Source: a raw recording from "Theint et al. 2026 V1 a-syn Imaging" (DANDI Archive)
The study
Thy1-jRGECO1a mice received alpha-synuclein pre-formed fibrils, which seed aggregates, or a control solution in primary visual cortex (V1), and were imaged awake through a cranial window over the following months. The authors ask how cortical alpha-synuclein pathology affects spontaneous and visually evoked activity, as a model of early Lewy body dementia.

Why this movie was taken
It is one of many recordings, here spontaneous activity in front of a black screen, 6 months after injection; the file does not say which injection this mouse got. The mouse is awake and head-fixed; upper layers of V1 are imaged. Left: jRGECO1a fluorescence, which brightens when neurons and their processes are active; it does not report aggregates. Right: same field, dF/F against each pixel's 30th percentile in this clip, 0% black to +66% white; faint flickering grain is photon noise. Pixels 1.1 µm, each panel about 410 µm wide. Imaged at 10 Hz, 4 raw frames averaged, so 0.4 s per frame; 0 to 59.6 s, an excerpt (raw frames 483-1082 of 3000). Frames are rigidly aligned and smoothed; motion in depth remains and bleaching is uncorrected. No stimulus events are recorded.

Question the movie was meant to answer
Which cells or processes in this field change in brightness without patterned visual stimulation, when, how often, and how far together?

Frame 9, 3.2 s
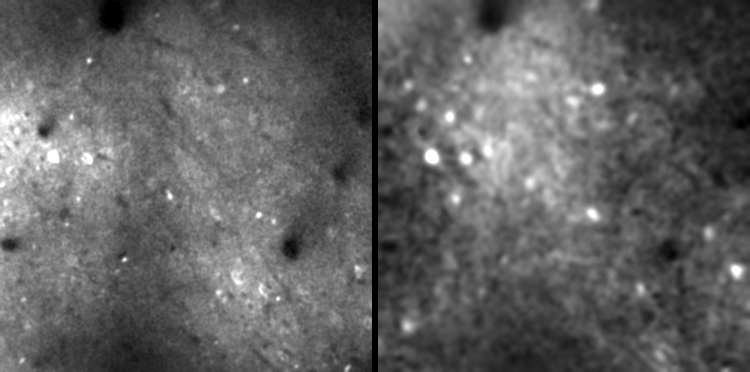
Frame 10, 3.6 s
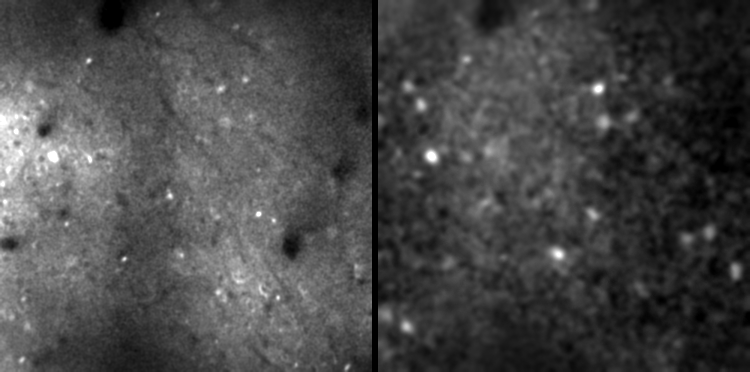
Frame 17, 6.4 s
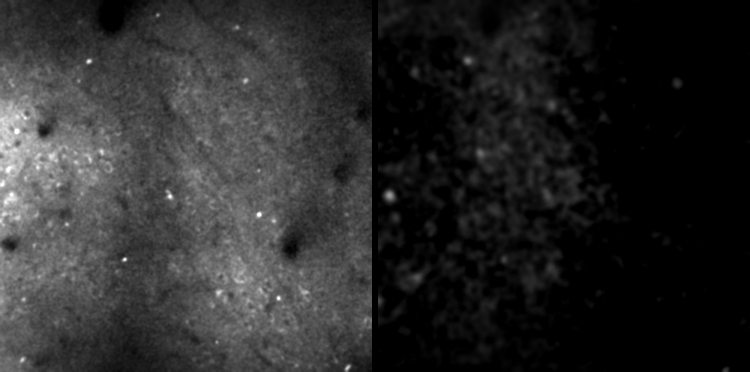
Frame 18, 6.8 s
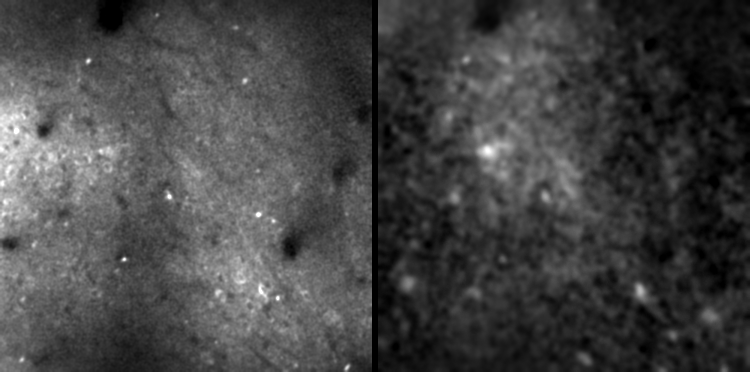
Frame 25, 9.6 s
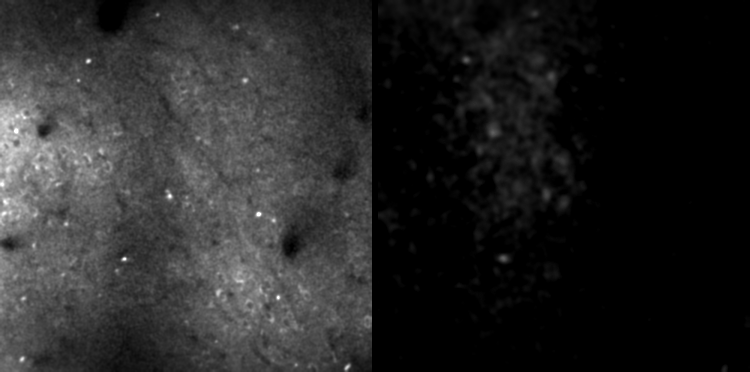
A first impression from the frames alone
The surges at 3.2 s and 25.2 s light up largely the same constellation of sites. In the close-ups, about six compact sites fall at nearly the same places in both surges, 22 s apart. They include the soma beside the bright neuropil, a site near the vessel hole, two sites around the band and the strong site just beyond it. The surge at 47.6 s shares far fewer. The notes stress changing leaders, so this repeat is not explained. One reading is reactivation of a neuronal ensemble. The other is that the brain moved to the same depth twice and brought the same cells into view; both surges coincide with large changes in fine structure, and the same vessel hole appears dark in both. Either answer matters, because the artefact would imitate an ensemble.

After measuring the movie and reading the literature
Six spots light together in two brain surges
In one minute of recording from one mouse's visual cortex, two bursts of activity 22 seconds apart shared 6 of the 16-17 strongest bright spots in each; those six also tended to vary together at other times, which fits ordinary shared activity better than the tissue moving twice to the same depth.

Two brief, field-wide surges at 3.2 s and 25.2 s share 6 of 16 and 6 of 17 strong sites. So a repeated subset is there, and 'largely the same constellation' is not. The overlap count itself is weak: allowing for how often each site is active elsewhere, 3.4-3.5 are expected (p about 0.09), and a lower threshold gives no excess (p 0.52). Across all surge pairs, overlap is near chance in this clip (64 against 59.5) and in four other movies. Random placement would give 0.15-0.25, but that ignores busy cells.

The more telling test removes both surges and asks whether the six still vary together. They do: mean pair r 0.35, against 0.06 for activity-matched sites and 0.13 for sites lit in only one surge. This leans on frames 92-110. Without them r is 0.22 (p 0.001 and 0.016), and with the field mean also removed 0.13 (p 0.014 and 0.046), so the link survives but is modest. It is not special to this pair: 7 of 11 testable surge pairs here pass the same test at uncorrected p<0.05, against 2 of 10 in the same mouse's gratings movie and 0 of 2 in another mouse; two movies were not testable. I claim it for six sites in one clip of one mouse.

Did the brain visit the same depth twice? A shift probably occurred at 3.2 s: three puncta stepped up and relaxed over 30-40 s. I chose those for that step, so I also used landmarks not chosen by time course. Among 22 unsaturated puncta away from active sites, changes at the two onsets do not agree (r -0.05), and they are smaller at 25.2 s. With all 45 puncta, some saturated, the correlation is 0.34, and inactive pixels show a weak common change (r 0.10). The 25.2 s and 47.6 s surges resemble each other more in these measures, yet share sites only at chance. Five of the six sites were near baseline at frames 11-17 while the first shift persisted. A brief small movement at each surge is not excluded without a depth stack.

I favour ordinary structured spontaneous activity. What drives it, arousal, movement or wiring, is untested. Averaging over 0.4 s means 'together' is no finer than that; it does not explain recurrence 22 s later. The nearest paper opened, PMC8376248, reports partly preserved spontaneous V1 ensembles above shuffled data; only this instance is left as new. The source paper could not be opened, and nothing here bears on alpha-synuclein.

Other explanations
1) Same depth twice: about 7% as main cause. Against: on landmarks not chosen by time course, unsaturated and over 7 px from active sites, steps at frames 9 and 64 do not agree (22 puncta, r -0.05; 31 unsaturated puncta, r -0.04), and the steps are larger at 9 (rms 1.68) than at 64 (0.88); the chosen index is 1.53 at frame 9 and 1.03 at 64, unchanged from 1.04 at 63; quadrant lateral shifts were at most 0.6 px. For: with all 45 puncta the steps correlate at 0.34 (saturation contributes: punctum 258,214 is 41% saturated pixels), several landmarks dip in frames 9, 64 and 120 alike, and onset changes on inactive pixels correlate at 0.10, extreme for distant pairs. But 64/120 has more (0.12; all-puncta 0.58) with chance site overlap. A brief small movement is not excluded.
2) Chance overlap of busy sites: about 18%. For: the frequency-matched counts above. Against: leave-out p 0.0003-0.016 without field-mean regression, 0.014-0.046 at the strictest.
3) Shared arousal, running or whisking drive: not separable from the favoured reading, since behaviour is not in the file. Regressing the field mean lowers r from 0.35 to 0.28, and from 0.22 to 0.13 without 92-110, so part of the link is field-wide.
4) Processes of one cell: about 3% for the whole set; they span over 300 px, but (71,116) is narrow and (214,213) a doublet.
5) Vessel hole dark in both: uninformative, as dim pixels are damped in the right panel (inference).

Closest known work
PMC8376248 (passages opened), Long-term stability of cortical ensembles, is nearest. Same: spontaneous co-active groups in awake mouse V1 layer 2/3, recurring above shuffled data with partial membership. Differs: GCaMP6, 5-min sessions over weeks, locomotion recorded; here one 60-s jRGECO1a clip, six sites, mouse of unstated treatment. Left as new: only this instance, no new principle.
PMC7318612 (passages opened): z-shifts of a few microns imitate activity; somata less affected than boutons. Differs: boutons, two colours, reference volume.
PMC8643497 (passages opened), PFF-seeded S1: pairwise correlations raised in whisking, not in stationary epochs. Differs: S1, striatal injection; no surge-by-surge site overlap in passages read.
PMC6181368 (not opened; listed): the Thy1-jRGECO1a mice.

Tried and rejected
Cannot be run: all 3000 raw frames, a depth stack, behaviour, and matching the field across movies. Random-displacement null: too lenient. Whole-image structure correlation: 0.72 for 9/64 against 0.71-0.75 for other pairs with frame 9, not discriminating. First puncta list included active cells and saturated spots; the three-puncta index was selected by its step at frame 9, so unselected unsaturated landmarks were added.
Processing: 4-frame averaging (0.4 s) can merge sites firing at different moments into one frame, so 'together' means within 0.4 s. The 30th-percentile baseline of the 60-s clip and the damping of dim pixels affect amplitudes; I know no way they would create compact matching sites, and these are also visible in the left panel. Rigid alignment leaves depth motion. The excerpt is one fifth of the recording, so which sites count as 'busy' is poorly sampled. A single plane cannot separate depth from activity fully. Checks and part of 21 failed on code errors and were rerun.

